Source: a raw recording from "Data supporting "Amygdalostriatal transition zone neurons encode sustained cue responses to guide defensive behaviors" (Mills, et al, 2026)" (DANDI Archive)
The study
The amygdalostriatal transition zone (ASt) lies between the amygdala and the tail of the striatum. The authors recorded Drd1a- or Drd2-expressing neurons there in freely moving mice during a reward-tone/shock-tone task or contextual fear conditioning, to ask how they represent threat and reward cues and how this relates to defensive behaviour.

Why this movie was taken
It is one trial (imaged trial 3 of 31) from an unpaired control, male Drd1a-Cre mouse 6886, whose tones do not predict reward or shock. The tone is the control counterpart of the shock tone: on at 7.6 s, nominally 10 s long. Shock or reward deliveries are not logged. Port entry 0.0 to 0.2 s; fast body movement about 1 to 3 s. One-photon head-mounted Miniscope; unnamed calcium indicator, brighter when a neuron is active. Left: fluorescence, mostly out-of-focus glow. Right: change from each pixel's baseline (30th percentile of this clip), smoothed over space and 3 frames, diffuse background subtracted, sensor stripes removed; active cells appear as bright spots, paired light/dark edges are residual motion. Authors' motion-corrected movie; 2 raw frames averaged per frame, about 0.13 s apart, 0 to 21.07 s. Scale not recorded; view may be rotated or mirrored. Not chosen for content; may be uneventful.

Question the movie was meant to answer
Does local fluorescence in Drd1a-expressing ASt cells change during the trial, where and when, and is any change related to the unpaired tone?

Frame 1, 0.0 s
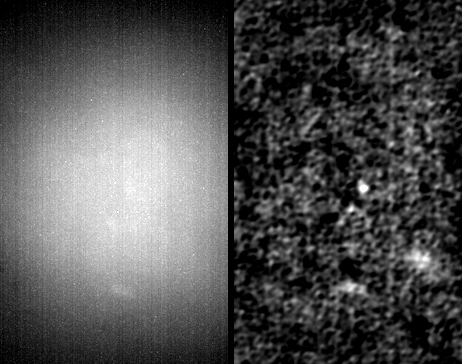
Drd1a-expressing cells of the ASt carry a calcium indicator here, so fluorescence follows spiking indirectly, through calcium entry. In striatal tissue most such cells are GABAergic spiny projection neurons. They usually rest hyperpolarized and near-silent until converging excitatory input, typically cortical, thalamic or amygdalar, drives them to fire; dopamine acting on D1 receptors raises cAMP and makes them more responsive to that input. Calcium then enters through voltage-gated channels and clears more slowly than the spikes, so activity should be sparse and outlast its trigger. In this unpaired mouse the coming tone predicts neither reward nor shock, so the trial asks whether sound alone, or movement, recruits these cells.

At the start, well before the tone, the population is mostly quiet but a few sites are above their own clip baseline. One compact, soma-like spot near the centre of the field is strongest and is the best candidate cell. A weaker spot beside it and two broader patches are harder to read: the tissue sits about half a pixel from its usual place, and one patch overlies a faint fixed blur in the raw glow, so residual motion probably makes that patch and much of the weaker spot. The other patch could be out-of-focus cells or neuropil. The mouse is at the port now, but one frame cannot show whether this activity began with port entry or is a decaying earlier transient.

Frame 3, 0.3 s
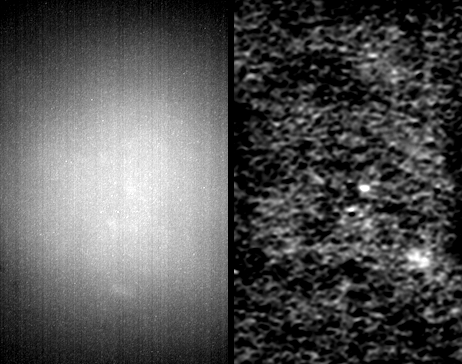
The same small set of Drd1a-expressing cells stays elevated and no new cell is clearly recruited as the mouse leaves the port. The soma-like spot near the centre and the broad patch off to one side hold their places and their brightness. Persistence over 0.3 s is expected whether these cells are still firing or have stopped, because calcium is extruded and the indicator releases it more slowly than spikes end. With no rise visible, port entry cannot be named as the trigger; these transients may well have begun before the clip.

The patch over the faint blur in the raw glow fades together with the dark area beside it, while the blur itself stays, as residual tissue motion would do. The weak neighbour of the central cell now has a dark edge too, so it is doubtful as a cell.

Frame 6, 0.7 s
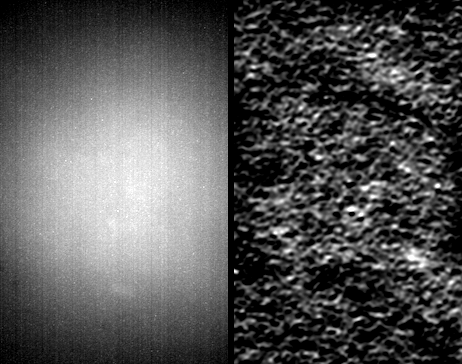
The strongest candidate Drd1a-expressing cell, the soma-like spot near the centre, loses about half of its signal by 0.4 to 0.5 s and then holds that level, as an elongated spot, to 0.7 s. If this was a real transient, firing had slowed or stopped and calcium was being pumped out of the cytoplasm while the indicator released it. A sudden halving followed by a plateau is a poor fit to clearance alone, however. Over the same interval the mouse starts to move, the tissue displacement grows from about 0.8 to 1.2 pixels, and a thin, dark, curved band, possibly a vessel, becomes more distinct. Part of the dimming is therefore probably the cell being moved, which makes the earlier reading of this spot less certain.

The broad lateral patch loses only about a quarter of its signal and keeps its place. That would fit lingering calcium in out-of-focus cells or neuropil, but the growing displacement leaves motion open. A tiny point near the field edge brightens, but it is smaller than the other spots and is not convincing as a newly recruited cell. With the tone still seconds away, none of this can be a response to it.

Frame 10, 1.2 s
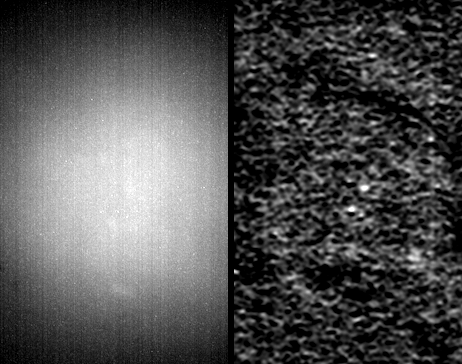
One Drd1a-expressing cell near the centre probably fires again: a compact, soma-like spot emerges at the place of the elongated remnant and by about 1.1 s is back to nearly its starting brightness. A short burst would do this, with spikes opening voltage-gated calcium channels faster than the cell can clear the calcium. The tissue is at its largest displacement, a little over one pixel, from 0.8 to 1.1 s, and that hardly changes as the spot brightens, so motion alone does not readily explain the rise.

The neighbouring spot is different. It stays at one level for as long as the tissue is displaced and shows no rise of its own, so it is probably a fixed structure made visible by the shift.

The cell's rise comes around the start of fast movement at about 1 s. Striatal projection neurons often fire around movement onset in other work, but frame smoothing blurs the order here, and the sharp vessel-like band shows that motion remains strong. The broad lateral patch holds steady rather than decaying. Any recruitment is local and precedes the tone by more than six seconds.

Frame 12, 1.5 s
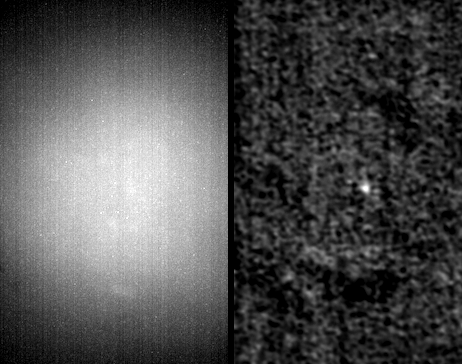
One Drd1a-expressing cell near the centre of the field now looks convincingly active: its soma-like spot persists from 1.2 to 1.5 s and becomes rounder and more isolated, while signals that look like motion fade around it. The tissue displacement drops from about 0.9 to 0.4 pixels, the vessel-like band breaks up and the streaky texture weakens, yet this cell stays. That favours a real calcium transient, with the cell either still firing or not yet clearing the calcium from a brief burst. A faint blur lies at the same place in the raw glow, but it was there before, so some shift of a fixed structure is not excluded.

The neighbouring spot is lost by 1.5 s as the displacement eases, which fits motion. The broad lateral patch vanishes between 1.2 and 1.3 s, within a single frame. Calcium does not clear that abruptly, so at least its end, and probably most of the patch, was a change in how the displaced tissue was aligned rather than silent cells emptying. Only the central cell is clearly elevated during the fast movement, which is compatible with sparse movement-related firing, but one coincidence cannot establish it.

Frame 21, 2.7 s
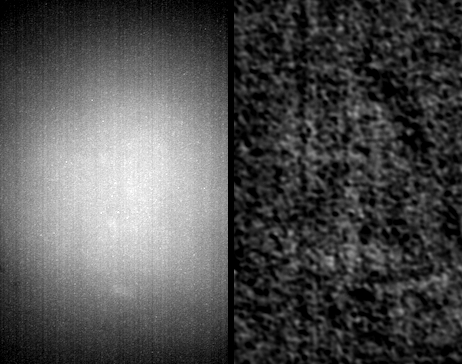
The Drd1a-expressing cell near the centre stops firing and clears its calcium during the fast movement: its signal declines in place from 1.2 s, has about halved by 1.7 s and reaches background at about 2.0 s. A fall spread over most of a second fits calcium extrusion and unbinding from a fast indicator after a brief burst. A dark oblique band and a broad pale zone nearby strengthen meanwhile, so the tissue is not still, but its sideways displacement is small and steady, about 0.3 to 0.5 pixels, over the later part of the decline. Slipping sideways is therefore a weaker explanation than calcium clearance, although a focus change cannot be ruled out.

A weak return at the same site at 2.3 to 2.4 s lasts only a frame or two. A few spikes could produce it, but a second spot appears and fades with it and that one is largely accounted for by the displacement, so renewed firing is not shown. By 2.7 s neither is visible. Fast movement brings no sustained or widespread recruitment of these cells, leaving a quiet field about five seconds before the tone.

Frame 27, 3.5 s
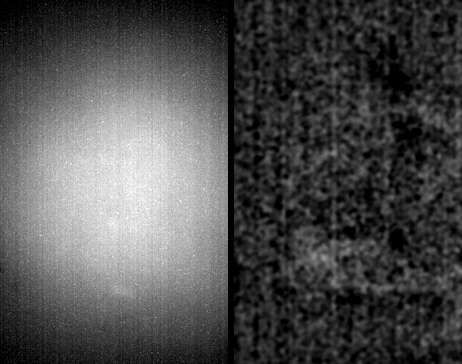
The Drd1a-expressing cells stay mostly quiet as the fast movement ends, with no sustained, soma-like signal appearing. One compact spot, away from the central candidate cell and not over either faint blur in the raw glow, sharpens at 2.8 to 2.9 s, then merges into a diffuse patch by 3.2 to 3.3 s. A short burst in one cell could do this, but the spot sits within a broad pale zone bordered by dark areas that changes shape with it, so residual tissue shift is at least as likely.

That zone contracts to a dim patch by 3.5 s, while the streaky texture eases, as expected if the brain is settling in the skull; weak neuropil or out-of-focus calcium could contribute. The dark oblique band outlasts the movement, though it is broken into pieces. If it is a vessel, movement-related dilation could also darken it, because hemoglobin absorbs light, so I would not read it as reduced firing. The tone is still about four seconds away.

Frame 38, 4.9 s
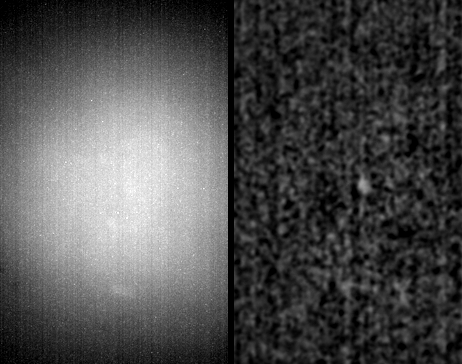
One Drd1a-expressing cell near the centre of the field probably begins a calcium transient, about two seconds after fast movement ended and 2.7 s before the tone. Its position is barely above background at 4.4 s, holds a weak spot at 4.7 s and a distinct soma-like one by 4.9 s. A short burst of spikes admitting calcium could produce this rise. It lies at or close to the earlier central candidate, so it may be the same cell.

This rise is more believable than the earlier ones because the signs of motion are fading: the pale zone disperses, leaving only a thin streak that also weakens, and the dark oblique band largely disappears. The brain has probably settled back, though a vessel returning to resting calibre could also lighten the band. A slight vertical tail suggests residual sensor striping adds to the spot. If real, this is sparse, spontaneous or internally driven firing, not a tone response.

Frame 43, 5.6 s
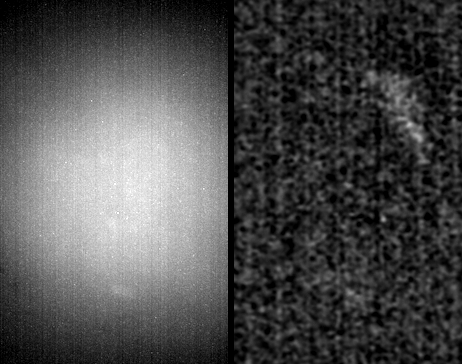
The central Drd1a-expressing cell lets its small transient fall: its spot dims by 5.1 s and is lost at about 5.3 s. The decline takes roughly half a second, short but possible for a few spikes read by a fast indicator. The mouse is nearly still and the tissue shows no sideways shift to match, so a small calcium signal remains the better reading, though it is weak and residual striping may add to it.

A larger structure then brightens on one side of the field, emerging as a faint patch around 5.2 to 5.3 s and sharpening into a curved band by 5.6 s. The band is far longer than the soma-like spots and has a mottled texture, so it is unlikely to be one cell. It runs along much of the same course as the oblique band that was dark during and after the fast movement, so one structure has gone from darker to brighter than its baseline. A vessel is the likeliest cause: widened or fuller around movement and narrowed afterwards, it would first absorb more light and then less. Blood volume and vessel diameter are known to change fluorescence this way without any calcium change (PMC12119086). Tissue shift is less likely with the mouse nearly still; synchronous calcium entry in neuropil remains possible. The tone is still two seconds away, so it cannot be the cause.

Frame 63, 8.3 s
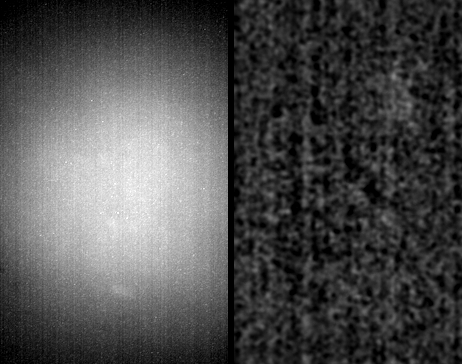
The Drd1a-expressing cells show no visible response in the first 0.7 s of the tone. No soma-like spot appears at 7.9 or 8.3 s, and no site rises above the level that noise alone reaches in quiet parts of the trial; only faint vertical striping from the sensor strengthens. Sound alone has therefore not produced a detectable local calcium rise so far, although firing too weak or too deep to show through the glow would be missed. The mouse was already motionless about a second before the tone and stays so, so its immobility is not a reaction to the sound.

The one clear event is the curved band, which began before the tone. It is strongest and broadest around 6.0 s, then fades in place to a dim patch by 8.3 s, with no break at tone onset. Body tracking shows no movement and the tissue no matching shift, so motion is now an unlikely cause. A rise within about a second followed by roughly two seconds of decay along a long curved edge fits a vessel returning to its resting calibre best; calcium clearing from neuropil or a group of out-of-focus cells would also fit the time course.

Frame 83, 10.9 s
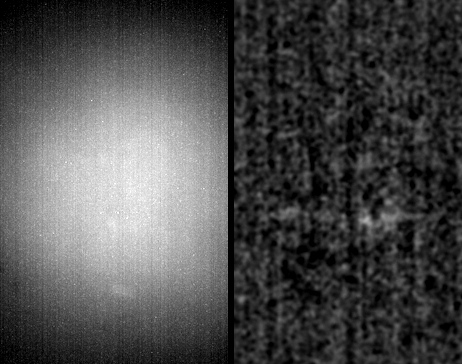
The Drd1a-expressing cells still show no response locked to tone onset, but one or two near the centre of the field probably begin a small calcium rise well into the tone. The field has no distinct soma-like spot until about 10.0 s, when weak ones appear beside a sensor stripe. They dip and then strengthen, and by 10.9 s there is a compact spot with a broader neighbour. A build-up over nearly a second could reflect repeated spiking that admits calcium faster than it is cleared.

By 10.9 s a thin streak and a separate faint patch lie along the same line. The streak runs straight along the sensor's rows across much of the field, so it is probably partly sensor noise and makes the spot look stronger than it is. Tissue shift is less likely: the mouse is motionless and the tissue shows no measurable displacement. A start more than two seconds after tone onset fits spontaneous firing as well as a delayed tone response.

The curved band partly re-brightens around 9.2 s and is lost by 10.5 s, so it did not decay smoothly; with the animal still, that favours a slow vessel change over calcium clearance.

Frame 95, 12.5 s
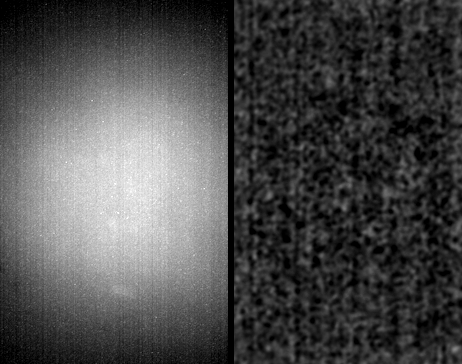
The Drd1a-expressing cells do not sustain the activity suspected at 10.9 s, and the population looks quiet until nearly five seconds into the tone. The compact central spot is lost by 11.2 s along with the thin streak and the separate patch in line with it, while the broader neighbour lasts as a dim patch until then and is gone by 11.5 s. A small calcium load could clear this fast with a fast indicator, and the spot rose well above the noise, so a few spikes in one or two cells remain plausible. The loss of the spot together with the row-wise streak means that sensor noise contributed too. A tissue shift that then reversed is not supported, because the mouse does not move and the tissue stays in register throughout.

From 11.5 to 12.5 s only fine noise and faint sensor striping remain. The continuing tone is therefore not holding any visible cell active. Probably the sound, which predicts nothing, brings too little excitatory drive to lift these neurons out of their hyperpolarized state, though weak or deep firing could be hidden by the glow.

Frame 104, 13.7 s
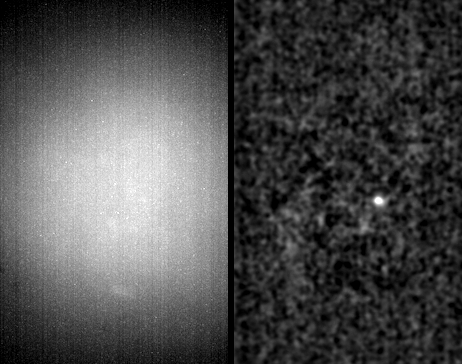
One Drd1a-expressing cell, slightly off the centre of the field, probably fires a burst about 5.7 s into the tone. Its site is indistinguishable from background at 13.1 to 13.2 s, is already strongly raised at 13.3 s, and becomes a compact, bright signal that stays in place at 13.6 and 13.7 s. Such a fast rise fits a brief volley of spikes, with calcium entering through voltage-gated channels faster than the cell can remove it.

This is the best candidate transient so far: it stands about ten times above the noise, has no clear paired dark edge, and arises while the mouse is motionless and the tissue is in register to within about 0.2 pixels. A weak, diffuse patch appears elsewhere over the same interval; with so little shift it is as likely to be out-of-focus cells or neuropil as motion. A decay slower than the rise would strengthen the case for calcium.

The rest of the population stays quiet. One cell active this late into the tone fits sparse spontaneous or internally driven firing at least as well as a delayed response to the sound, and a single trial cannot separate them.

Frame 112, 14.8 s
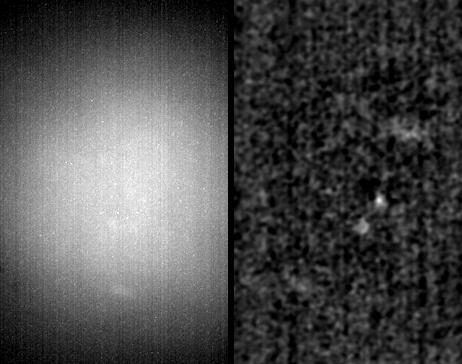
Two neighbouring Drd1a-expressing cells probably fire in sequence about six seconds into the tone. The first cell fades but stays visible in place at 14.8 s, over a second after its rapid rise. That slower decay, expected as calcium is cleared, strengthens the case made at 13.7 s for a real burst. The second cell's site is only faintly raised at 13.7 s, peaks at 14.1 s as a larger, brighter soma-like spot, and then declines steadily, halving in roughly 0.3 s, to a dim remnant by 14.7 s. The change image saturates at the peak, which hides the start of this fall. Fast GCaMP indicators halve in about 0.14 to 0.28 s in fly neurons in vivo (PMC10060165), so calcium clearance after a short burst can account for it, if the unnamed indicator is similarly fast.

The different time courses argue against one shared tissue shift making both spots, and the mouse is motionless with the tissue in register. A curved streak and a broad patch that come up elsewhere last about half a second to over a second; they may be out-of-focus cells or neuropil active at the same time.

Striatal projection neurons inhibit one another, so shared excitatory input is likelier than one cell exciting the other; coincidence is possible too. The late start still does not tie this firing to the tone.

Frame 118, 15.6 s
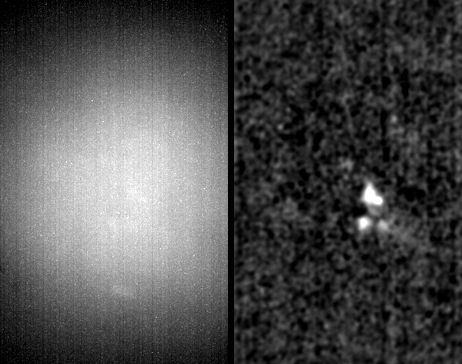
A small local group of Drd1a-expressing cells probably fires in overlapping bursts, the strongest activity in this trial so far. The second cell, a dim remnant at 14.8 to 14.9 s, brightens again abruptly by 15.1 s, as renewed spiking would produce. It reaches about 70% of its first peak and then declines by about a third by 15.6 s, although it still saturates the change image. The first cell fades almost to background by 15.2 s, then its site brightens again at 15.5 s together with a larger, brighter signal right beside it, probably another cell. By 15.6 s the two merge and show faintly in the raw glow. A weaker spot also peaks next to the second cell, with a diffuse tail that could be neuropil or out-of-focus cells.

The mouse is motionless and the tissue is in register, so shared tissue shift cannot make sites rise at different moments like this. Repeated, clustered firing makes coincidence less likely than I allowed at 14.8 s and favours shared excitatory input. In dorsolateral striatum, nearby direct-pathway neurons are most co-active at rest (PMC12844889), which this scene resembles. Coming nearly eight seconds into the tone, it is not an onset response; internal state could drive it as well.

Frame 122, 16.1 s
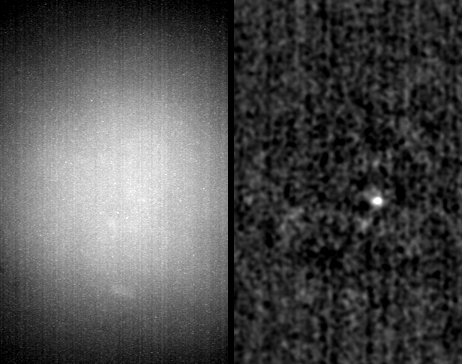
The burst in this local group of Drd1a-expressing cells is winding down, leaving one cell clearly active. The larger signal of the merged pair peaks at 15.6 s and is already falling at 15.7 s, halving in about 0.2 s, and is a faint halo by 16.1 s. The second cell, which had been declining since 15.2 s, dims to a weak remnant, and its neighbour and the diffuse tail sink into the background. The smaller member of the pair, at the first cell's site, stays compact and bright in place, so it is probably still spiking or clearing a larger calcium load.

This separation supports the reading at 15.6 s that the pair contains two sources. The near-simultaneous decline of the others could mean that shared excitatory input ended. The fast fall of the larger signal needs a fast indicator, or fading out-of-focus light, to be calcium alone; sideways shift is too small to explain it, and a fixed blur in the raw glow keeps its contrast, which argues against a focus change. The mouse, motionless until now, begins slight movements at about 15.8 s, so the group's peak came just before them, but one trial cannot link the two. The tone should still be on, about 8.5 s after onset, so its end cannot explain the decline.

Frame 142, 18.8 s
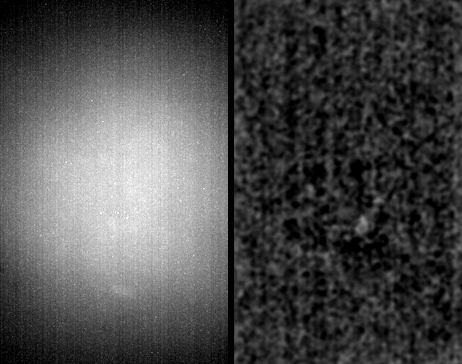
The last active Drd1a-expressing cell stops firing and clears its calcium, returning the local group to near rest. Its spot holds its place while shrinking from 16.1 to 17.1 s, is weak by 17.5 s and lingers until 18.4 to 18.5 s before almost reaching background. Falling in place with a half-time of between one and two seconds is what calcium extrusion and indicator unbinding should produce if they are prolonged by some late spikes, because this same cell's earlier burst fell faster. It is the most convincing calcium decay in the trial. The halo left by its larger partner disappears by about 17.1 s.

Most of this decline precedes the tone's nominal end at 17.6 s, so tone offset did not cause it, and no clear offset response follows. A weak patch returns at exactly the second cell's site at about 18.4 s, peaks near 18.7 s and persists at 18.8 s. The tissue shows no measurable shift then and the mouse hardly moves, so a little renewed firing is the likelier cause despite the dark area beside it. It comes about 0.8 s after the nominal tone end and is less than a third as strong as the second cell's main burst, too weak to call an offset response.

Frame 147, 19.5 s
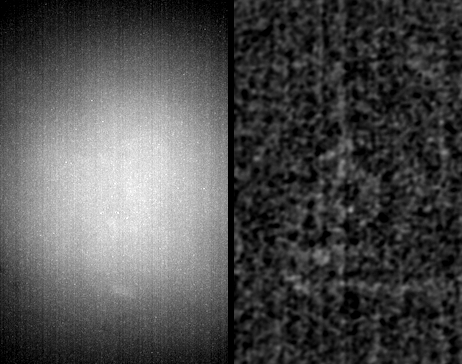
The local group of Drd1a-expressing cells falls quiet, with no convincing new burst about two seconds after the tone's nominal end. The weak patch at the second cell's site dims from 18.8 to 19.1 s, then breaks into small fragments, and the dark area beside it weakens over the same interval. The tissue stays in register until about 19.1 s, so this dimming is better read as a small calcium load being cleared than as motion.

A diffuse, soma-sized patch then appears at a new site by 19.3 s and persists at 19.5 s. A brief burst in an out-of-focus cell could do this, but a faint band and other pale patches come up with it, and part of the band lies next to a dark area by a fixed blur in the raw glow. The tissue begins to shift at about 19.2 s, reaching a third of a pixel by 19.5 s, as the mouse starts to move again, so motion is the likelier source. This patch is far weaker than the late-tone bursts and offers no good evidence of a tone-offset response.

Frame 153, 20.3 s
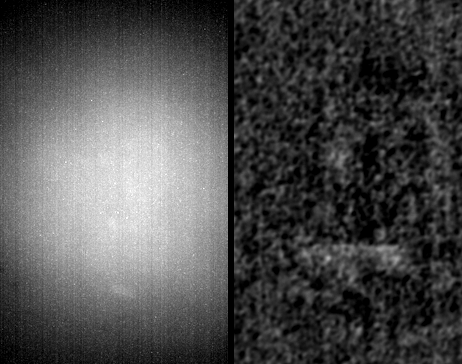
The brain is probably shifting under the lens again, and no Drd1a-expressing cell fires convincingly two to three seconds after the tone's nominal end. A broad band far longer than any soma emerges by 19.6 s, is strongest at 19.7 to 19.9 s and stays, more diffuse, to 20.3 s. Its straight upper edge and the dark areas beyond it do not fit the outline of a cell group. A curved streak beside the fixed blur in the raw glow rises with it and fades by 20.1 s, and the fine grain stretches first one way and then another, as expected when frames are being realigned.

The soma-sized patch I noted at 19.5 s is absorbed into this band, so it was probably an early part of the shift rather than a burst. A tiny point that peaks at 19.7 s is too small for a soma. Synchronous calcium entry in neuropil could add to the lingering band, but it would be hidden by the motion. A faint patch nearer the centre at 20.1 to 20.3 s is too weak to call activity.

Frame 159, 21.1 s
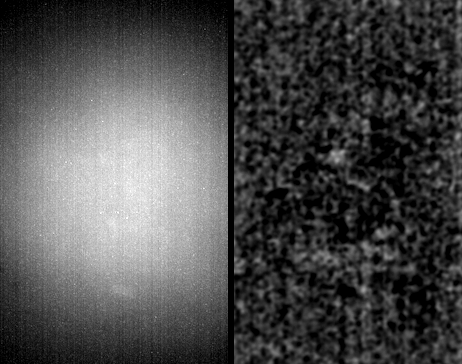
One Drd1a-expressing cell near the centre of the field may be weakly active as the clip ends, about three seconds after the tone's nominal end. The faint patch I called too weak at 20.3 s becomes more compact and soma-like by 20.7 s and holds its place to 21.1 s, rising to about four times the noise. A small calcium load from a few spikes, perhaps partly out of focus, would do this, so I now give it some weight. It stays dim, however; the mouse is moving faster than at any time since the early bout, the tissue is still slightly displaced, and dark areas and a thin curved line lie beside it, so tissue shift stays open.

The broad band fades while a slanted streak at one end sharpens at 20.5 to 20.7 s, breaks into two small spots and is nearly lost by 21.1 s. Lying against a dark area, it is probably motion at an edge.

Across this trial, the clearest activity is the local bursts about six to eight seconds into the tone, while the mouse was motionless. The central cell's earlier transients are next best. Without a response at onset or offset, one trial does not tie any of this to the sound.

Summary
Drd1a-expressing ASt cells, probably mostly spiny projection neurons, usually rest near-silent until converging excitatory input makes them fire; calcium then enters and is cleared over tenths of a second to a second or two. Here the population stayed mostly quiet. One compact spot near the centre was bright at 0.0 s, dimmed, rose again at 1.1 s as fast movement began, decayed by 2.0 s, and briefly returned at 4.8 s; most other signals before 2 s followed a tissue displacement of up to about 1.2 pixels. A band that was dark during movement turned bright along much of the same course from 5.2 s, before the tone, and was lost by 10.5 s, probably a vessel change. The mouse was motionless from about 6.3 to 15.8 s. No visible cell responded in the first two seconds of the tone, and a weak signal at 10.0 to 11.1 s was short-lived. From 13.3 s one cell, then a neighbour peaking at 14.1 s, then a small group by 15.6 s, probably fired overlapping bursts. Most had dimmed by 16.1 s, while one cell decayed in place until about 18.5 s. Afterwards only weak or motion-like signals appeared as the mouse began to move again.

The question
The movie answers this partly. Local fluorescence probably does change with activity: a few soma-like spots near the centre rise from 13.3 s, are strongest together around 15.6 s, and the last fades by about 18.5 s. The 15.6 s frame shows them best, bright in place against a quiet field, with a faint match in the raw glow. They arise with no tracked body movement and little tissue displacement, so motion is a poor explanation. Relation to the tone is not established. Nothing exceeds the noise in the first 0.7 s of the tone, the strong bursts start almost six seconds in, and most of the decline precedes its nominal end at 17.6 s. A delayed response, spontaneous firing or an internal state during immobility all remain possible, and weak or deep firing could be missed. The immobility began before the tone, so it is not a reaction to it.

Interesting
1. Neighbouring cells burst in a staggered sequence (13.3 to 15.6 s) while the mouse is motionless. They may share excitatory input; in dorsolateral striatum, nearby direct-pathway neurons are most co-active at rest and cluster again around movement onset (PMC12844889). Fairly sure the activity is real, less sure of the cause or number of cells. Test: extract cells across all 31 trials and compare correlation with distance, at rest and in movement, against time-shuffled data and after correcting for shared glow, which can inflate local correlations.

2. The same sites are reused. The central spot of 0.0, 1.1 and 4.8 s stays within about two pixels, and lies about one spot-width from the upper pair of 15.6 s, so it is probably a separate cell. The compact signal at 10.9 s and the patch at 18.5 s overlap the second cell, so both may include real firing. This could mean a few excitable cells, or bright structures near the focal plane. Moderate confidence for the second cell, lower for the central one, which appears partly during motion. Test: match footprints across trials, and record a calcium-independent reference signal.

3. The band that darkens around movement and the curved band that brightens about two seconds after it are probably one structure passing below and then above its baseline over several seconds. Blood volume may rise with movement or arousal and then fall; blood absorbs light, so this alters fluorescence without calcium (PMC12119086). Moderate confidence, since the brightening comes with the mouse nearly still and survives correction for displacement. Test: label plasma or image at an isosbestic wavelength alongside accelerometer and pupil recordings.

